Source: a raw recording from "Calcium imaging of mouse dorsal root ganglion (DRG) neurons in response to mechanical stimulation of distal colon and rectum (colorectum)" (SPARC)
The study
The authors image thoracolumbar and lumbosacral DRGs, still connected ex vivo to the distal colon and rectum, to map sensory neurons responding to mechanical and chemical stimulation of the colorectum.

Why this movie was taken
It is one of many recordings made to characterise colorectal afferents and locate them in the ganglia; nobody chose it for what it shows, and it may be uneventful. It films the T12 DRG of a female mouse (29.9 weeks, saline group). VGLUT2 sensory neurons express GCaMP6f (brighter when calcium rises); widefield. The stimulus, read from the file name, is probably graded distension (steps from 15 to 60 mmHg); onset times are not recorded. Only a small share of a ganglion's neurons serve the colon. Top panel: fluorescence as deposited, reduced in size. Bottom panel: same field, aligned, each spot's rise over its baseline relative to its surroundings (black none, white 4%), lightly smoothed in space and time; it hides field-wide changes, and focus shifts, movement or debris can light it up. Rings or crescents there during tissue shifts are probably dust. 175 frames, one kept in 12 of 2100, so brief events can be missed; no time stamps (complete recordings of this series last about 30 to 35 s). Scale not recorded.

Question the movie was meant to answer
Do any neurons in this ganglion change their calcium signal during the recording, and if so where and when?

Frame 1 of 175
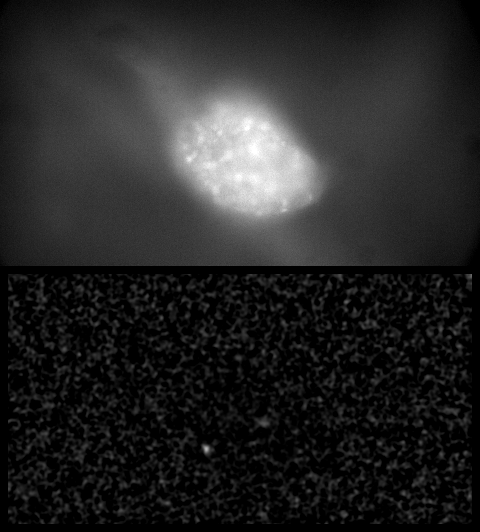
The T12 ganglion houses the cell bodies of spinal sensory neurons, each with one axon branch running to the periphery and another to the spinal cord. The nerve or root carrying those axons is probably the dim, out-of-focus strand tapering from one end. Only a few of these neurons are likely to supply the colon. When distension stretches their endings in the gut wall, spikes travel up the axon and can invade the soma, where voltage-gated channels admit calcium and GCaMP6f brightens. Graded pressure, if that is the stimulus, would test which cells respond and at what threshold.

At the start, most of the ganglion appears quiet. The bright somata against a diffuse glow mainly reflect differences in reporter level, resting calcium and depth, so brightness alone does not mark an active cell. One compact, soma-sized spot near the ganglion's margin, on the flank toward the strand's end, already stands above its baseline, and a much fainter patch lies near the centre. The marginal spot is probably a neuron with raised calcium, either firing spontaneously or already driven. A single frame cannot exclude movement or focus change; a smooth decay in place would support real activity.

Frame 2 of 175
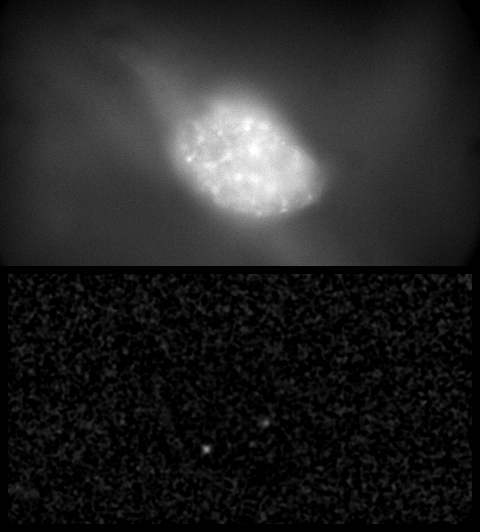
The same two small sites stay above baseline while the rest of the ganglion shows no convincing response, so there is no sign of wider recruitment. The marginal neuron holds its raised signal in place, as expected if calcium remains high in one soma. If this recording ran at the usual rate, only about 0.2 s has passed. In other neurons, GCaMP6f signals often outlast spikes by longer than that, so persistence need not mean continued firing.

The central patch is now a clearer, compact spot, which strengthens the case for a second active neuron. Whether its calcium actually rose is uncertain, because the background grain also dropped and temporal smoothing links neighbouring frames. Two fixed, separate spots without a matching shift of the ganglion argue against gross movement. With both already raised at the start, they may be spontaneously active; nothing yet ties them to distension.

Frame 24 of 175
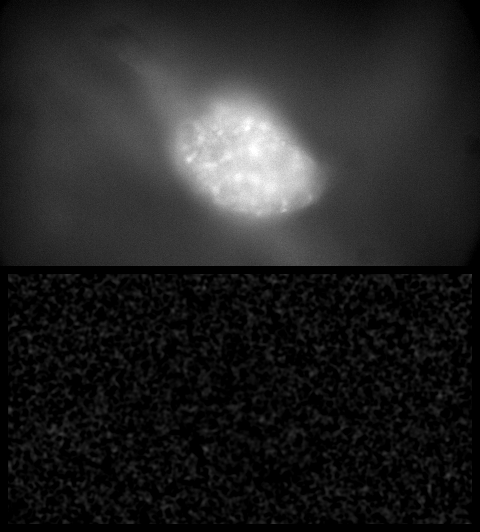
Both candidate neurons lose most of their raised calcium, and no others join in, so the ganglion has nearly fallen quiet about 4 to 5 s in, if this recording ran at the usual rate. The central cell drops first, from roughly 1.5% above baseline to about half that within the first 2 s, then lingers there before sinking into the noise near the end. The marginal neuron holds out longer at about 2 to 3%, dimming by half midway, recovering, dipping briefly again, then fading over the last second or so. A faint trace of it remains.

These dips and recoveries are not one smooth decay. They would fit a soma firing repeatedly, with each spike or burst adding calcium before pumps and buffers clear the last. In other DRG somata, GCaMP6f usually returns to baseline within 1 to 2 s of a spike (PMC6513768), so a signal lasting over 4 s suggests new spikes during this interval. Individual spikes cannot be resolved here.

The central cell does not share the marginal cell's dips, which makes a common input or a focus drift unlikely as the only explanation, and the tissue shows no visible displacement. Falling activity gives no sign of a distension response, and the pressure at this time is unknown.

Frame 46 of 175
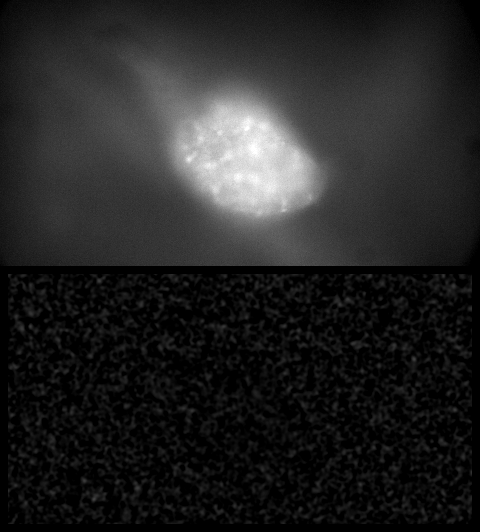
The ganglion stays nearly quiet through this interval, roughly 4 to 9 s in if this recording ran at the usual rate. The marginal neuron loses its last trace of signal within the first second and does not regain it. The central neuron shows a faint, diffuse glow again for about 2 s, at most 1% above baseline and clearest about a third of the way through, then sinks back. No other soma rises above the noise. The ganglion also holds its position and focus, so a gross shift is unlikely to be hiding a response.

The near-silence narrows the reading of the early signals. Regular ongoing firing in the marginal neuron would probably have brought its calcium back up by now, so a single bout that ended fits better than a brief pause. The central cell's weak return would fit an isolated spike or two, or slow clearance of its earlier calcium, though it is close to the limit of detection. Fading only at the start could also reflect focus settling or local bleaching, but the dips and recoveries in the marginal cell argue against bleaching alone.

If the colon was being distended here, no neuron in focus responded strongly. Low pressure, few colonic cells in this plane, or spikes adding too little somatic calcium would each explain that.

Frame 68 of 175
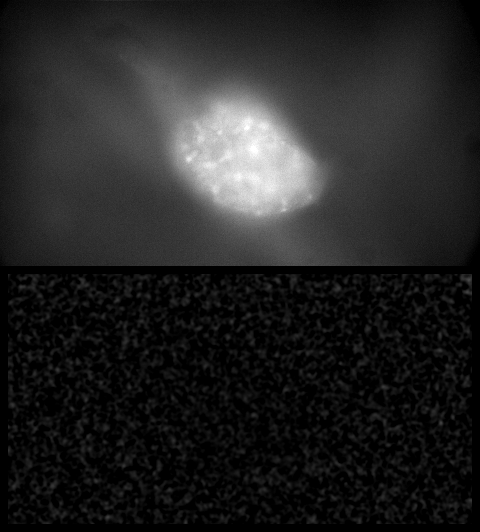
The ganglion's neurons stay quiet through this interval too, to about 12 to 13 s if the recording ran at the usual rate. No soma rises above the noise for more than a moment. The marginal and central neurons stay at baseline, and the ganglion keeps its place and much the same focus.

The longer silence makes regular pacemaker-like firing in the marginal neuron less likely. A single early bout or a settling artefact remains the simplest reading, though sparse firing with long gaps is possible. Most sensory neurons with intact endings fire little without a stimulus, so a resting ganglion would probably look like this.

If pressure was already rising, any colonic neurons in focus were below threshold or fired too few spikes to give a detectable calcium rise. Without a pressure record, this silence cannot separate unstimulated neurons from unresponsive ones.

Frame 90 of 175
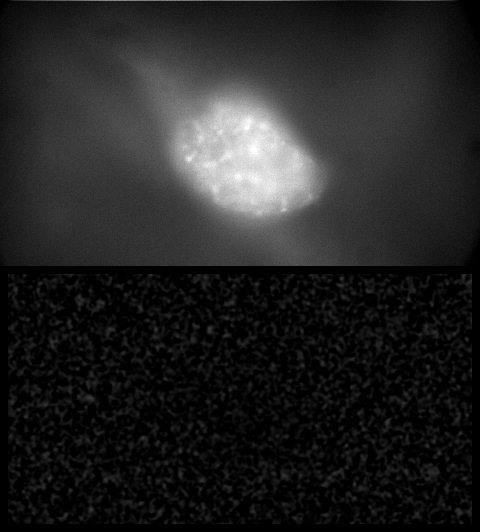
The T12 neurons remain quiet past the halfway point, to about 15 to 18 s if the recording ran at the usual rate. Neither early candidate neuron reactivates, and no soma holds a rise above the noise. The faint smudges that come and go are no stronger than the grain outside the ganglion, where there are no cell bodies to respond.

Near the end the ganglion makes a small, abrupt jump, a few percent of a soma's width, and stays displaced. A similar jump comes at nearly the same point in two other recordings of this ganglion and in one from another mouse's L6 ganglion, so it is probably driven by the timed stimulus, perhaps a pressure step pulling on the attached nerve. No neuron brightens with it.

Many lumbosacral colorectal afferents respond at every pressure step, but near threshold they may fire only a few spikes over seconds (PMC6513768). If pressure has stepped up, such neurons are probably absent from this focal plane, or their spikes raised somatic calcium too little to detect. High-threshold afferents may still be untested. A slow calcium rise shared across the ganglion would be hidden by the local comparison.

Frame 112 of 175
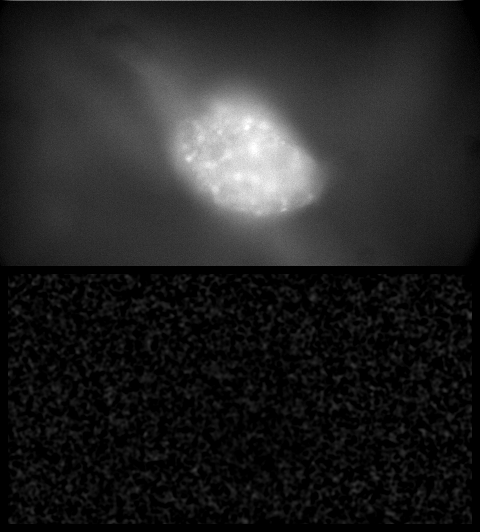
The T12 neurons stay silent through this interval, to about 19 to 22 s if the recording ran at the usual rate, although the ganglion remains slightly displaced throughout. The marginal and central neurons stay at baseline, and the flicker over the ganglion is no stronger than that outside it, so no soma shows a calcium rise. If the displacement marks a pressure step in the colon, which is a guess from its abrupt start, no neuron in focus responded to it detectably.

The ganglion's overall glow, which the local comparison cannot judge, keeps sinking slowly, as bleaching would produce. That makes a large calcium rise shared by many neurons unlikely, though a small one could be offset.

In other DRG somata, a single spike usually raises GCaMP6f by more than 3% and decays over 1 to 2 s (PMC6513768), long enough to survive this frame sampling. A strong response in a focused neuron would therefore probably have appeared, though a few spikes in a dim or out-of-focus cell could be missed. Colonic afferents driven by distension probably lie out of focus or in other ganglia. In male mice, tracing found most distal-colon afferents in L6 and only a few scattered in T10 to T12, while T12 served the proximal colon more (PMC11263295).

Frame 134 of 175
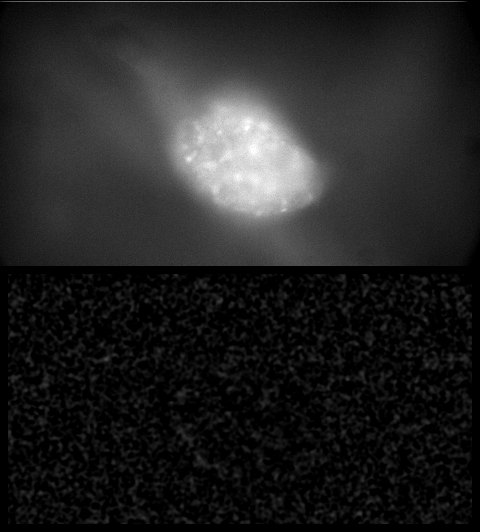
The T12 neurons still show no convincing calcium response, to about 23 to 27 s if the recording ran at the usual rate, even though the ganglion itself moves. The marginal and central neurons have not reactivated, and no soma rises steadily above the noise.

The ganglion first relaxes most of the way from its earlier displacement, then jumps abruptly by nearly a tenth of a soma's width, about 21 to 24 s in, and stays displaced. Image stabilisation hides most of this. The same sequence comes at almost the same frames in two other recordings of this ganglion and in an L6 ganglion from another mouse, so bath flow or random drift is unlikely. It is probably driven by the timed stimulus, with a stronger pressure step tugging on the ganglion through its nerve, but no pressure record confirms this.

Later in the displacement, the ganglion's edge on the strand side carries a few faint, diffuse patches, barely stronger than the grain. They follow the border rather than filling a soma, and the texture of the cells there looks slightly different, so movement explains them better than firing. If this is a distension step, no neuron in focus answers it with a detectable calcium rise.

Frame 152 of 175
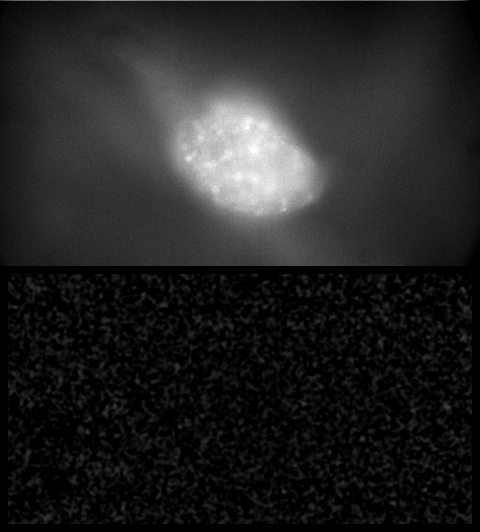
The T12 neurons stay quiet to about 26 to 30 s, if the recording ran at the usual rate, while the ganglion springs back most of the way toward its earlier place. It stays displaced for most of this interval, then returns abruptly about 25 to 29 s in. The displacement lasted roughly 4 to 5 s. That matches the 5 s pressure steps this kind of preparation has been given in published work (PMC6513768), so this is probably the end of the strongest distension step, though no pressure record confirms it.

The possible recruitment at the strand-side edge does not develop. The patches there sink into the grain within about a second, and one spot along that border flickers faintly again midway, then disappears. Another faint spot, below the centre, shows only around the spring-back. A firing neuron would be expected to brighten in its own soma and decay over several frames, so movement remains the better explanation. The slightly altered cell texture also largely goes as the tissue settles back.

The marginal and central neurons have now been silent for most of the recording. If the displacement was distension, even high-threshold colonic afferents were either not in focus here or fired too little to detect.

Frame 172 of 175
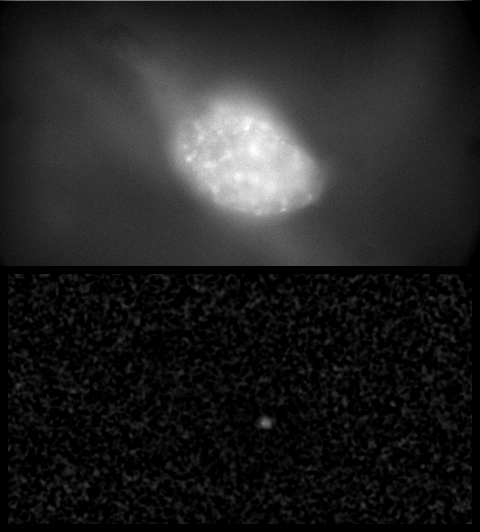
One neuron near the ganglion's centre becomes active at the very end, in an interval roughly 26 to 34 s in if the recording ran at the usual rate. Its signal rises faintly to about 1%, nearly sinks into the grain, then returns at the same spot and climbs over about a second to 2 to 3% above baseline, a compact, soma-sized signal. The pause and stronger return fit a few spikes followed by a burst, each admitting calcium faster than pumps clear it. Out-of-focus glow from surrounding cells probably dilutes the true change.

The ganglion drifts only slightly, and the brighter somata and the edge stay dark in the local comparison, so movement is a poor explanation. The cell matches the early central candidate's position to within a small fraction of a soma, so it is probably the same neuron, which favours sparse, intermittent firing over a settling artefact. A site at the same place also brightens briefly in two other recordings of this ganglion, near their start.

The faint rise begins 2 s or more after the ganglion's last abrupt movement, the probable end of the final pressure step. A direct response to a distension onset is therefore unlikely, and spontaneous firing fits better, though a delayed after-response cannot be excluded. The marginal neuron stays silent.

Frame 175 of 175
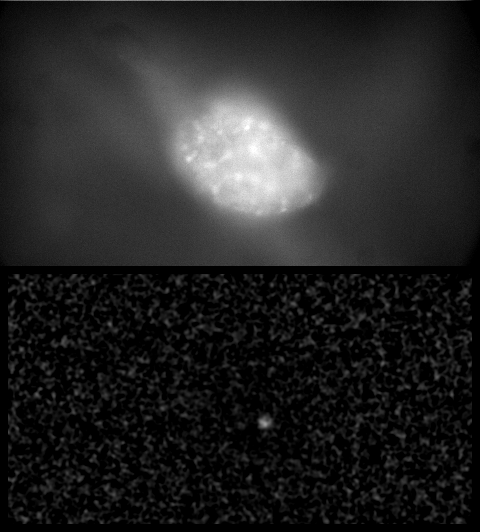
The central neuron keeps its calcium high as the recording ends. Its signal climbs further in the first frame or two, to about 2.5 to 3% above baseline, then roughly levels off without moving, spreading or recruiting a neighbour. Over about half a second, if the recording ran at the usual rate, such a plateau fits continued spike-driven calcium entry balancing clearance, or simply GCaMP6f's slow decay after a burst. The final frame's coarser grain, probably from smoothing at the movie's end, makes its last level uncertain.

The ganglion holds position and focus, and the rise is also present in the raw fluorescence when the soma is compared with its surroundings, though it is too small to catch the eye. A calcium rise in one soma remains the best reading, but its fall is never seen.

Overall, one central neuron activates late, while the marginal and central signals at the start are less secure because their onsets were missed. Most T12 neurons show no detectable response. The late activity follows the probable pressure steps rather than starting with one, so spontaneous firing is more likely than a distension response, but neither this nor whether the cell serves the colon can be settled without a pressure record.

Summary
The T12 ganglion holds spinal sensory neurons whose peripheral axons carry spikes from target tissue. Spikes that invade the soma open calcium channels, and GCaMP6f brightens until calcium is cleared. All times assume the usual recording length.

Two sites were already raised at the start: a compact marginal soma (2 to 3% above baseline) and a fainter central one (about 1.5%). The central signal halved first and lingered. The marginal one dipped, recovered and was nearly lost by about 4 to 5 s. The central site glowed faintly again for about 2 s, then every soma in focus stayed near baseline until close to the end.

During that silence the ganglion moved abruptly in steps: slightly from about 15 to 22 s, and by nearly a tenth of a soma's width from about 21 to 29 s, lasting 4 to 5 s each. The same steps recur at nearly the same frames in two other recordings of this ganglion and in one from another mouse, so they probably mark the last two distension pressures. No soma brightened convincingly with them; the faint edge patches during the larger step fit movement.

A few seconds after the last step ended, a central neuron rose faintly, dipped, then climbed to a clear, compact signal of 2 to 3% that lasted to the final frame at about 30 to 35 s. It matches the early central site, so the same neuron was probably active twice. Repeated spiking is the likely cause, but spikes were not resolved.

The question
Largely answered for where and when. One central neuron raises its calcium late: faintly around frames 158 to 164, then strongly from about frame 167 to frame 175. The central and marginal sites are also raised from frame 1 and have mostly faded by frame 24, with a faint central return around frame 31. Their onsets were missed, so these early signals are less secure. Frames 46, 90 and 152 show no convincing response elsewhere.

The movie does not show whether any of these cells serves the colon. No neuron visibly responded during the probable pressure steps at frames 88 to 112 and 121 to 145, and the late rise began after them, so spontaneous activity is more likely than a distension response. The step timing is inferred from tissue movement, not from a pressure record. Brief events, small field-wide changes and out-of-focus neurons could also have escaped detection.

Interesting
1. The central soma appears active at both ends of the recording, and a site at the same place brightens near the start of two other recordings of this ganglion. Sparse spontaneous firing fits best; a delayed after-response to distension is possible. Confidence is moderate to high that it is one cell and low to moderate on cause. Longer full-rate recordings with a pressure trace and undistended controls, then nerve block, would test this.

2. The ganglion's stepwise movement could serve as a built-in clock for a stimulus whose timing was not recorded. Confidence is moderate, because the steps recur across recordings and mice and match published 5 s pressure steps (PMC6513768), but a valve or pump disturbance at the same times would look alike. Recording pressure alongside tissue displacement, with the colon connected and then cut free, would test it.

3. The marginal neuron dips and recovers before falling silent, without the central cell following. Repeated bursts could top up its calcium, or it could be recovering from an earlier stimulus. The lack of shared dips and the distance between the cells argue against coupling or a common focus drift. Confidence is low to moderate. Recording before illumination-matched stimulation, with soma electrophysiology, would separate these.

